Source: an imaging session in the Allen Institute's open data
# A four-hertz rhythm in the visual cortex of a mouse that stopped playing

A mouse was meant to lick whenever a pattern of stripes changed. After about five minutes it largely gave up, and for most of the next hour it sat still in front of a motionless picture. Its primary visual cortex held a precise image of the stripes, and in the still mouse the image grew stronger while they stayed on. Yet every few seconds the population sank to a lower level and pulsed in unison, about four times a second.

The cortex spent a quarter of the still time in these bouts. They were rare on a grey screen, and one free drop of water, which set the mouse moving, banished them for about 25 seconds. They quietened the deeper cells most, but they never came close to erasing the picture. The session shows a sensory circuit that changes its strength from second to second while keeping its content.

## The circuit and the experiment

Primary visual cortex receives the eye's signals through the thalamus. They arrive mainly in layer 4 and pass up to layers 2 and 3, where cells prefer edges of a particular orientation and position. Layer 1, at the surface, holds a sparse set of inhibitory cells. The cortex also projects back to the thalamus, and this loop can either relay steadily or oscillate.

This six-month-old male mouse carried a fast calcium indicator, jGCaMP8s, confined to the cell bodies of both excitatory and inhibitory neurons. The recording follows 3,157 cells in a column 400 µm wide, at eight depths from 44 to 322 µm. That runs from layer 1 to roughly layer 4, and perhaps into layer 5, since cell bodies were a fifth wider at the deepest level than at 244 µm. Each depth was imaged 9.5 times a second. Because the depths were visited in four successive pairs, activity shared by the column could be followed at 38 samples a second.

The task was an early stage of change-detection training. A static grating stayed on for typically 9 s and was then replaced, with no gap, by one at right angles. Premature licks postponed the change. There were two vertical and two horizontal gratings. I call the members of a pair twins and take them to differ in the position of their stripes. A lick within about a second of a change earned water, and ten misses in a row brought a free drop with the next change. Five minutes of grey screen preceded and followed the hour, and a short film came last.

After five introductory free drops, the mouse answered 10 of 16 changes, and then only 29 of the remaining 295. It never ran, but shuffled the wheel in short spells, mostly backwards. It was moving or licking for 16% of the task. For 54% it was still, meaning at least 3 s away from any lick or wheel movement.

## A still picture and a still mouse

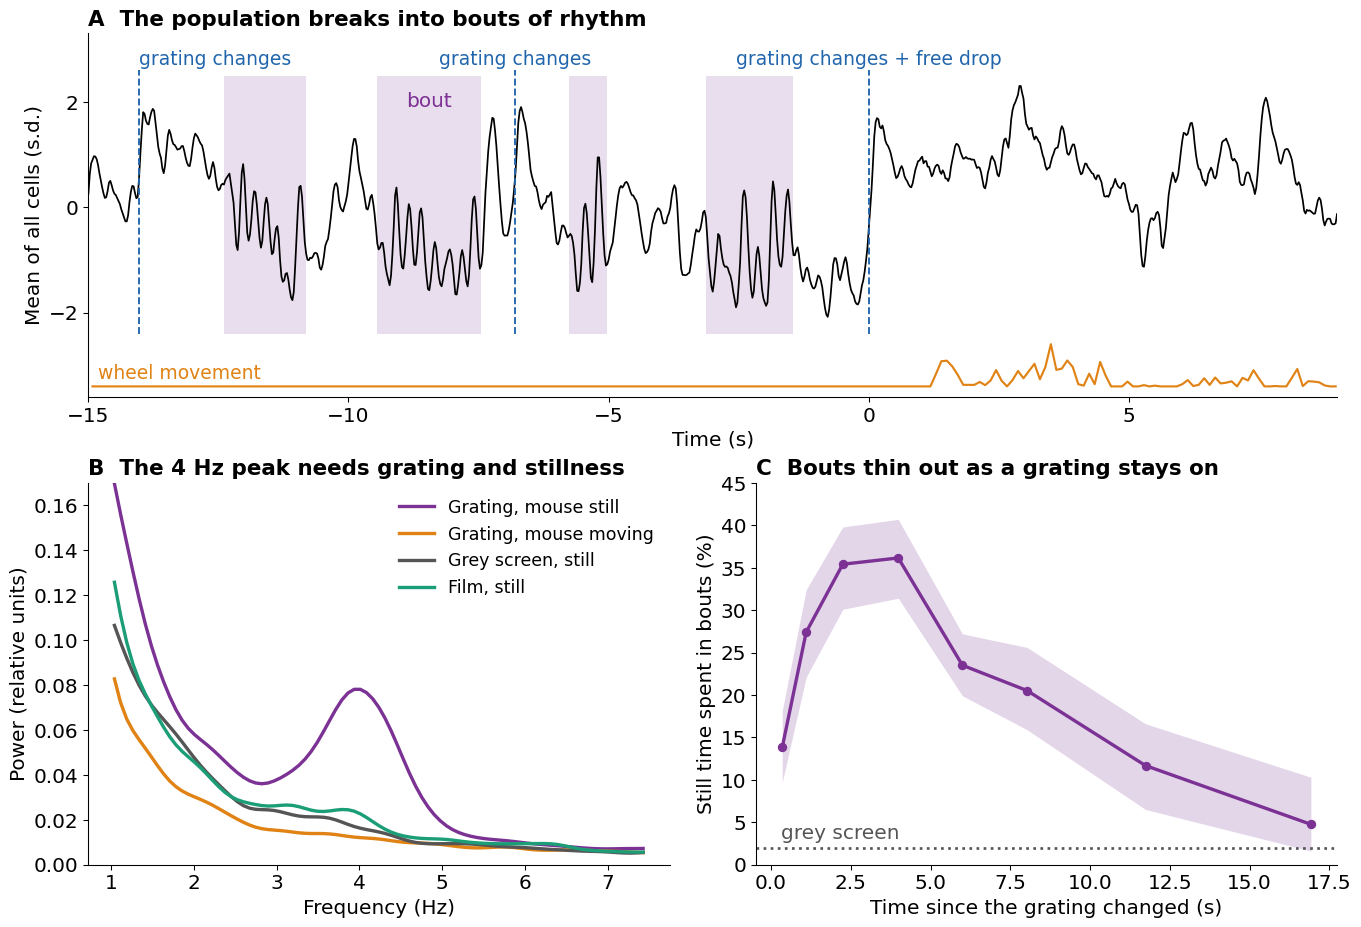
**1. The column breaks into bouts of 4 Hz rhythm.** The task hour held 436 bouts, each a strong population oscillation lasting at least 0.7 s (panel A). The median bout lasted 1.2 s, or about five cycles. The frequency was strikingly fixed: a median of 4.1 Hz, with four in five bouts between 3.8 and 4.4 Hz.

The rhythm depended on both the grating and stillness (panel B). Bouts filled 25% of still time with a grating, or 13–34% with stricter or looser definitions. They filled 1% of moving time, 2% of still time on grey and 3% during the film. They took up 24% of still time in the last five minutes of gratings and none of the first two minutes of grey, so the difference is unlikely to be slow drift in the animal's state.

A fresh grating was the most effective (panel C). Bouts occupied 36% of still time between 1.5 and 5 s after a change, and 5% beyond 14 s. The decline also appeared within single presentations through which the mouse never moved.

Three quarters of the cells (76%) followed the beat, from under half at 85 µm to 99% at the two deepest levels. Some of this is glow from neighbours: with all surrounding background light subtracted, a severe test, over a third remained. Brain movement is a poor explanation. It should brighten some cells and dim others, yet no cell beat against the rest, and tuned cells beat 35% more strongly under their own preferred grating.

Other work describes a 3–5 Hz rhythm in mouse visual cortex that visual stimuli evoke and that lowers responsiveness (Einstein et al., 2017). It has been tied to the loop with the thalamus (Nestvogel and McCormick, 2022). This is probably the same rhythm. The beat came first in the middle of the column, at 204 µm, as did the response to a change of grating. It appeared about 20 ms later in layer 1 and 7–9 ms later at the three deepest levels. That would fit volleys entering where visual input does and spreading up and down, though cell types may also differ in calcium speed. The thalamus itself was not recorded.

One result sits less well with earlier reports. Einstein and colleagues found the rhythm at both high and low arousal, whereas movement almost excluded it here. Four days of familiarity with a grating are also known to promote similar oscillations (Gao et al., 2021), which a single session cannot test. Within this hour the bouts did not build up. They filled 37% of still time in the first ten minutes and 20–26% thereafter.

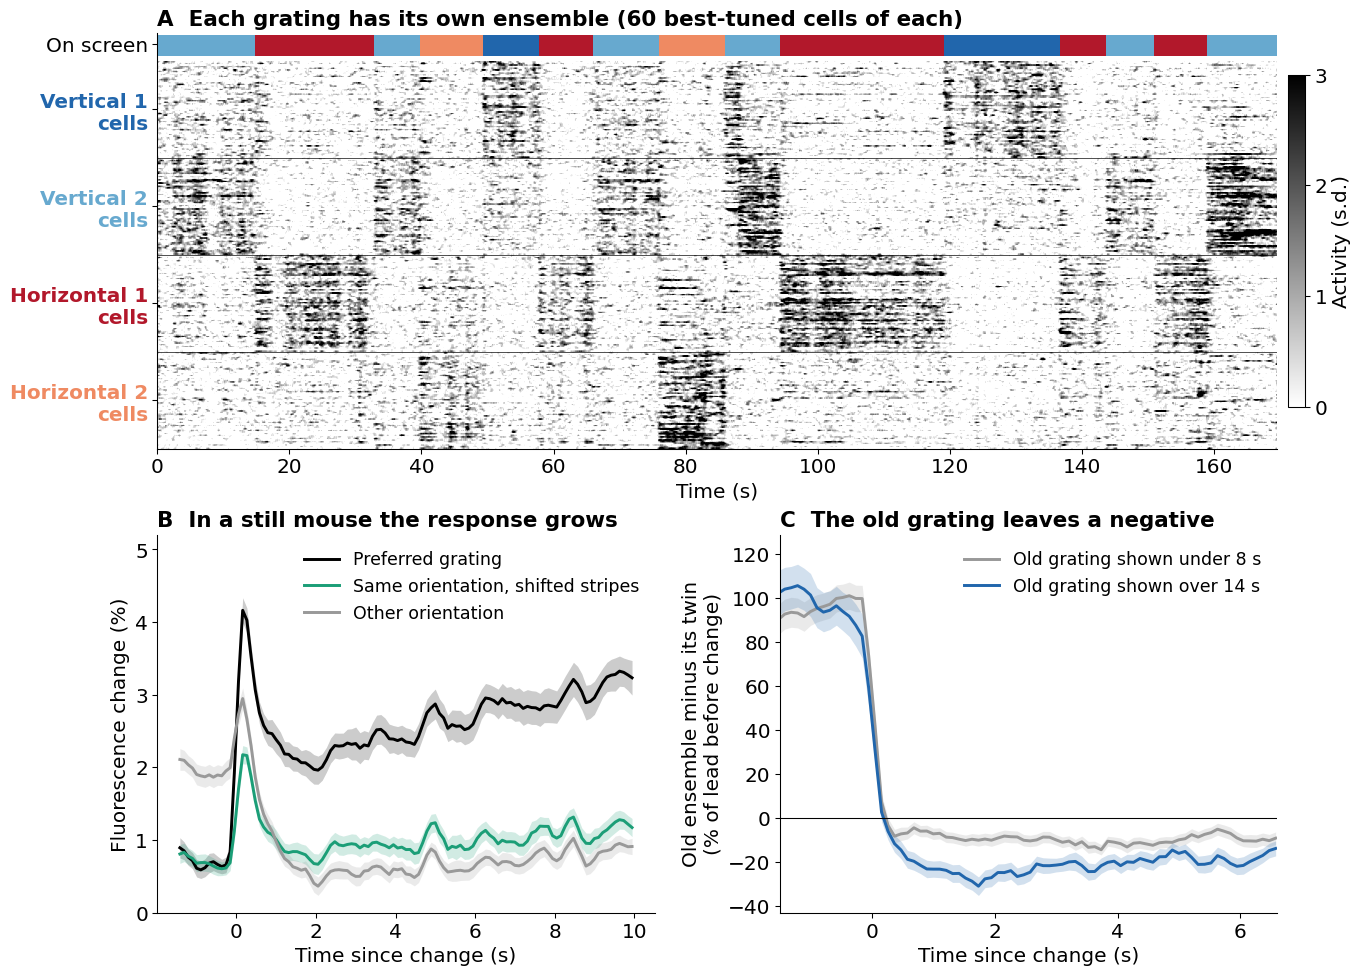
**2. Four ensembles hold the picture, and in a still mouse they strengthen with time.** Each change set off a brief burst, significant in half of all cells and over within a second. After it, a specific group of cells stayed active until the next change (panel A). Between 2 and 6.5 s after a change, 70% of cells distinguished the four gratings, against 0.1% with the labels shuffled. The share rose from 56% at 85 µm to 85% at 322 µm, in line with the known rise of responsiveness with depth (O'Herron et al., 2020).

These cells cared about more than orientation: 60% of them also told their preferred grating from its twin. That is the behaviour expected of simple cells, which need light and dark bars in particular places. I call each grating's tuned cells its ensemble. The "grating signal" below is how far cells' activity under their preferred grating exceeds that under the other orientation, with preferences established on separate trials.

A motionless image might be expected to fade through adaptation. Instead, after the opening burst and a dip, the response climbed (panel B). In 45 long presentations without any movement, the grating signal was 28% larger at 7–10 s than at 1.5–4.5 s, and it rose in 36 of them. Across all long presentations, including those with rewards and movement, it rose only 8%. The thinning of bouts probably explains about half of the growth in the still mouse, since the rise outside bouts was 14%. The rest could be recovery from inhibition recruited by the change, or slow accumulation of calcium.

The two orientations were not equally stable. The population pattern resembled the wrong twin about 16% of the time for vertical stripes but only 1% for horizontal ones. Such mistakes lasted over 2 s on 17 occasions for vertical stripes and once for horizontal. Head-fixed mice move their eyes mainly sideways (Meyer et al., 2020), which would shift vertical stripes across a receptive field and leave horizontal ones in place. Gaze is therefore my guess at the cause, but it was not measured.

**3. Each grating leaves a negative of itself.** When a grating disappeared, its ensemble lost its lead over the twin ensemble within about 0.3 s and then fell behind (panel C). Underneath the new picture, the cortex thus leaned faintly towards the previous grating's twin. The reversal followed 81% of 338 changes and averaged 14% of the former lead. It was still 12% six seconds later.

Longer exposure left a deeper mark, mainly because the old ensemble sank further: 10% after gratings shown for under 8 s, and 21% after those shown for over 14 s. The effect was equally large in uncorrected fluorescence and nearly so on unrewarded trials. Lingering calcium would have produced the opposite sign.

This looks like a negative afterimage, and adaptation of the retina to the bright and dark bars would produce it. Fatigue of the recently active cortical cells would too, and the session cannot separate them. Either way, some stage of the pathway was adapting even while the cortical response was growing.

## What the rhythm changes, and what stops it

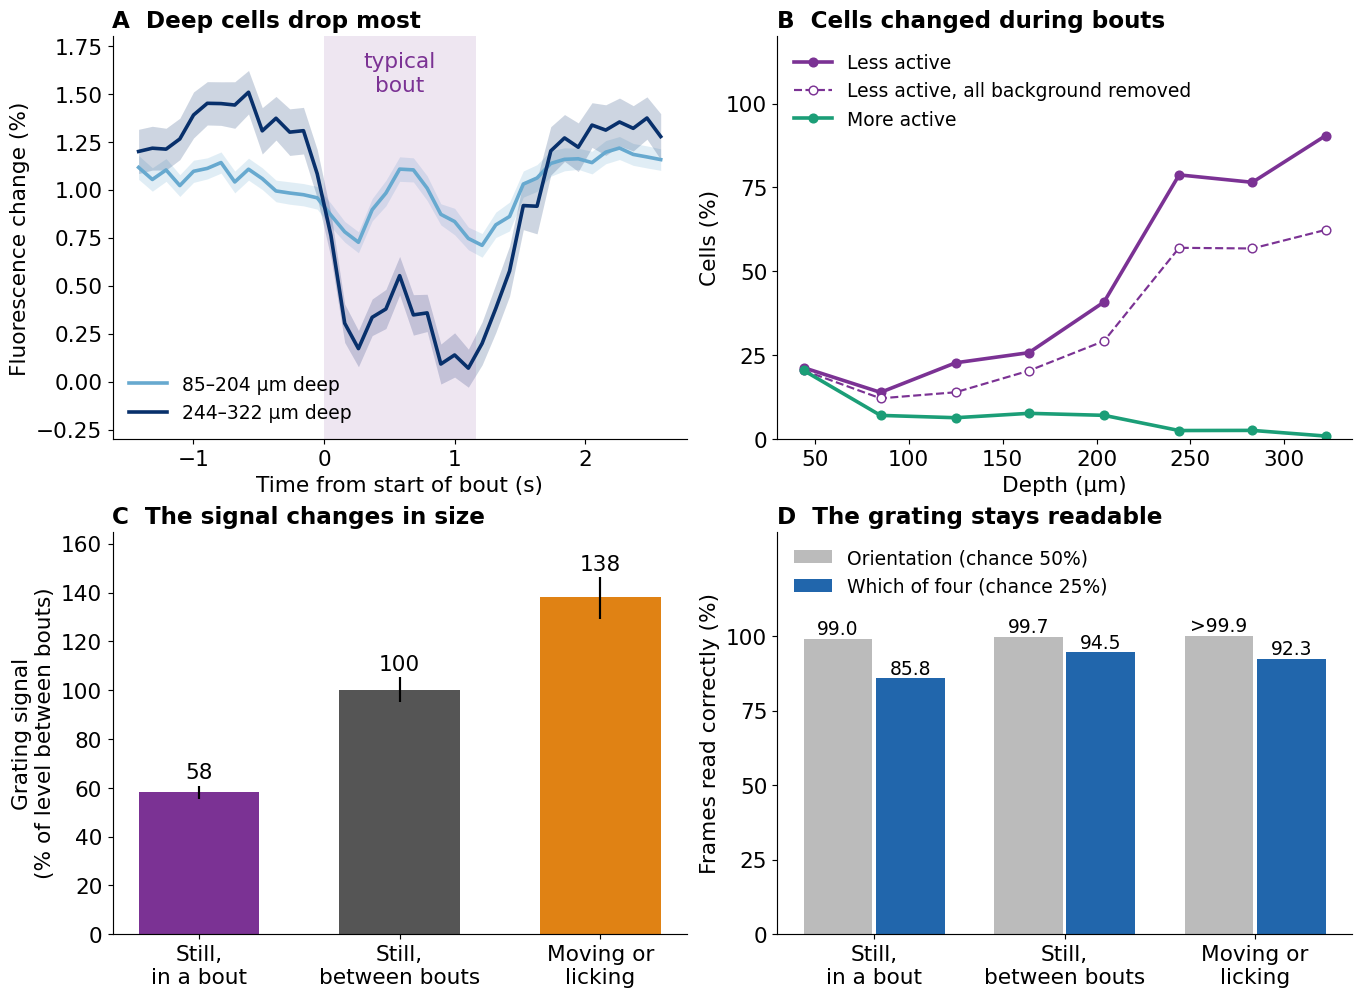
**4. Bouts turn down the deeper cells but spare the message.** Although the cells pulsed together, their average activity fell (panel A). At 244–322 µm, 81% of cells were less active in bouts than in the still periods between them, and 2% were more active. At 85–204 µm only 26% were less active (panel B). With all background light removed the contrast remained, at 59% against 19%. Layer 1 was split evenly, with 21% of its 122 cells going down and 20% going up.

The grating signal shrank to 58% of its level between bouts, with a 95% interval of 55–61% (panel C). It shrank in the upper levels too, to 63%, against 54% in the deeper ones. A plausible reading is that steady thalamic drive gives way to brief volleys separated by silence. Cells that depend most on steady drive would lose the most, while upper cells would recover much of their activity from the synchronous volleys.

It is tempting to conclude that the rhythm blinds the cortex. The data go against this. During bouts, a single tenth-of-a-second snapshot of the population still gave the orientation correctly 99% of the time, on trials not used to learn the patterns. It identified which of the four gratings was showing 86% of the time, against 94% between bouts (panel D).

Nearly all of the 25 changes that arrived in mid-bout were correctly represented within about half a second, though their opening burst peaked 16% lower. The new orientation was readable after 268 of all 272 missed changes, and the burst did not differ reliably between hits and misses.

Bouts did mark a mouse that was unlikely to respond. It answered no change that arrived in mid-bout, and only 3 of 98 with a bout in the previous two seconds, against 36 of 213 others. But 29 of its 39 answers came on the change straight after a reward, when bouts were scarce. Leaving such changes aside, it answered 2 of 94 and 8 of 153, too few to tell whether a bout itself does harm. Since it ignored most changes even without the rhythm, the main failure probably lay in motivation, or in a link from seeing to licking that was still weak.

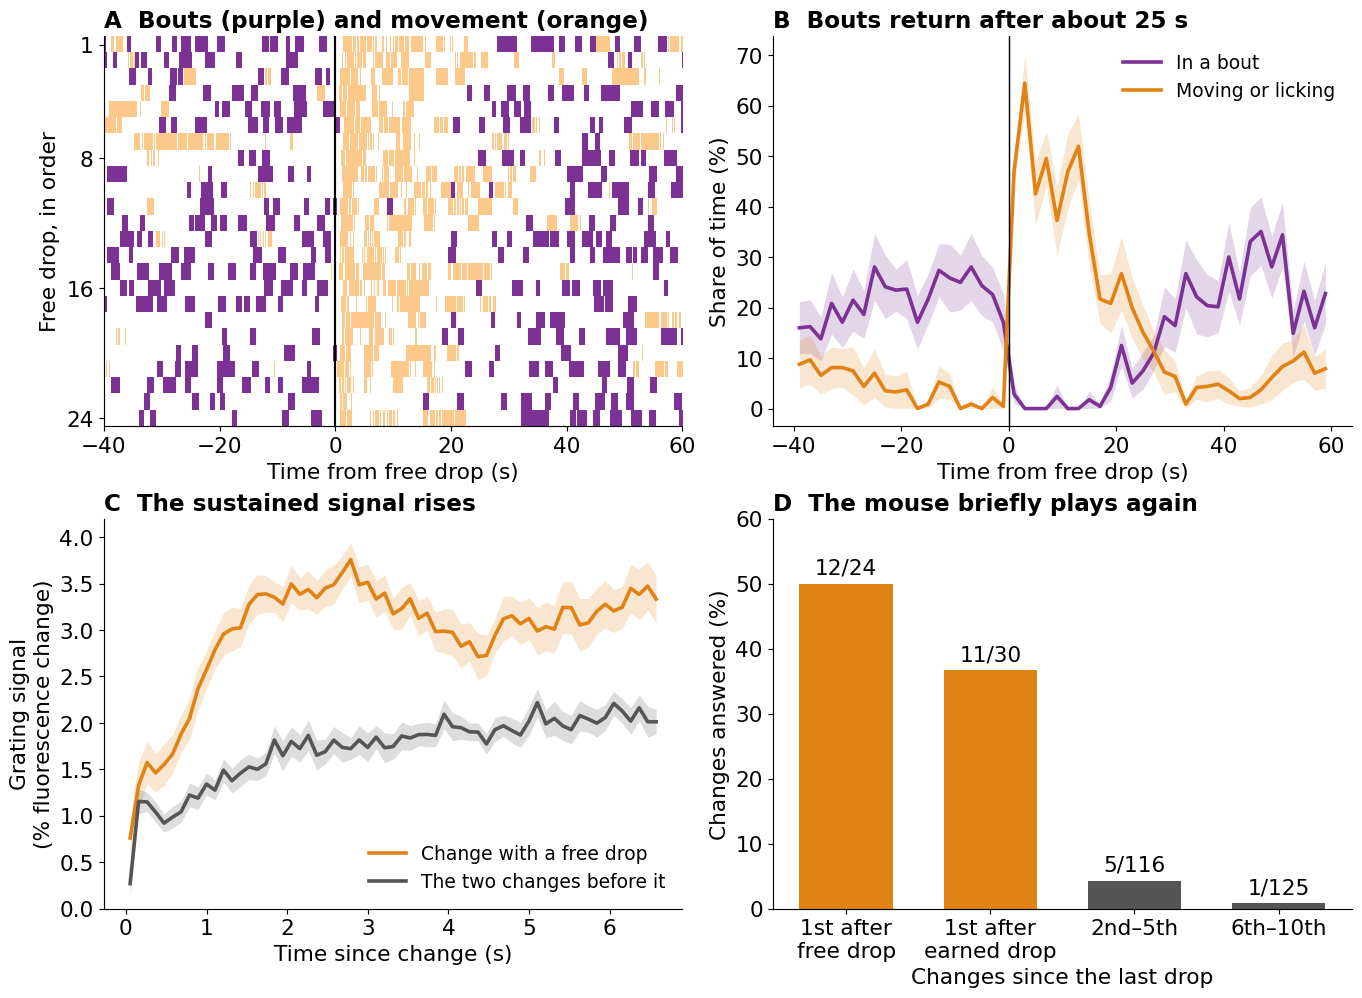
**5. One drop of water rouses the mouse and stops the rhythm for about 25 seconds.** The 24 free drops that followed runs of misses form a natural experiment, because the apparatus chose their timing. Bouts filled 24% of the 20 s before a drop and 1% of the 20 s after it (panels A and B). The next bout came a median of 26 s later, compared with 3 s after the preceding, unrewarded change. Bouts vanished equally when the mouse earned no further water.

The sustained grating signal rose to 1.7 times its size on the two preceding presentations, and it was larger after 23 of the 24 drops (panel C). The rise was the same in upper and deeper cells. It developed over one to two seconds, as the mouse began to drink.

Behaviour revived on the same timescale (panel D). The mouse answered 12 of the 24 changes that came next after a free drop, but only 1 of the 125 that came sixth to tenth after any reward. Some of this was general eagerness: after a free drop it also licked in roughly 10–20% of comparable moments without a change.

The cortex and the animal thus cycled together, with a free drop typically every two minutes. No special reward signal is needed to explain this. After a drop the mouse licked and shuffled on and off for about 18 s, and bouts returned some 9 s after it settled, much like the 7 s that followed an unprompted fidget. Unprompted movement also raised the grating signal about as much as movement after a drop. Arousal is the likely link, since acetylcholine and noradrenaline are known to move the thalamus from bursting towards steady relay.

## Single cells

**6. Fidgeting excites nearly half the cells and inhibits few.** No running was needed for the state to matter. During shuffling or licking, 46% of cells were more active than in still periods between bouts, and 3% were less active. With all background removed the figures were 33% and 8%. The excited share rose from 21% at 85 µm to 73% at 322 µm.

Movement amplified vision as well as adding activity. Tuned cells gained about twice as much under their preferred grating as under the other orientation, so the grating signal rose by 38%. From bout to movement, the same picture therefore produced signals differing 2.4-fold. The larger signal bought no better identification of the four gratings (92% against 94%), perhaps because the eyes moved too.

In layer 1 a similar share of cells (45%) was excited by movement, but on average they gained about as much on grey as with a grating. Cells below layer 1 gained only about half as much on grey, or less. This rests on just 36 s of movement on grey. It hints that layer 1 receives a movement signal directly, while deeper cells partly use that signal to scale visual input. In other work some inhibitory types follow locomotion even in darkness, while excitatory cells largely do not, although there a grey screen served excitatory cells almost as well as a grating (Pakan et al., 2016). Cell types were not identified here.

**7. Gratings redistribute activity, and a few cells carry much of it.** In the still mouse, once the opening burst had passed, mean activity under a grating was no higher than on grey. The gain in one ensemble was offset elsewhere. Under the wrong orientation, 52% of tuned cells sat below their level in both grey periods and only 8% sat above both (42% and 19% with all background removed). Inhibition shared between ensembles would do this, as would the bouts. Reliable suppression by gratings taken together was uncommon, at 5–9% of cells. These estimates are rough, because the grey periods lay an hour apart.

Although most cells were tuned, just 4–7% of all cells supplied half of each grating's signal. Large calcium events, those exceeding five times the noise, were also rare and unevenly shared. The median cell produced 0.37 a minute, each about 0.6 s wide, and the busiest tenth of cells produced 42% of them. They probably mark bursts of spikes and miss most single spikes.

Their mean rate tracked the state of the circuit: 0.24 per cell per minute in bouts, 0.62 between bouts and 1.28 during movement. The synchrony of a bout is therefore probably built from small contributions by many cells, and large events become rarer while it lasts.

## What this session shows

In this one mouse, the screen decided which cells were active, while the animal's state and the age of the image decided how strongly and how steadily. The imaged levels drifted by at most 1.5 µm, and no cell appeared duplicated between neighbouring or simultaneously imaged depths. Pupil size and gaze were not available, so stillness is only a proxy for low arousal.

My guess is that the rhythm is what this thalamocortical loop does when a strong, unchanging input reaches an animal that has no present use for it. If so, it should recede on later days as the mouse stays engaged with the task. If it instead reflects growing familiarity with the stripes, it should become more prominent.

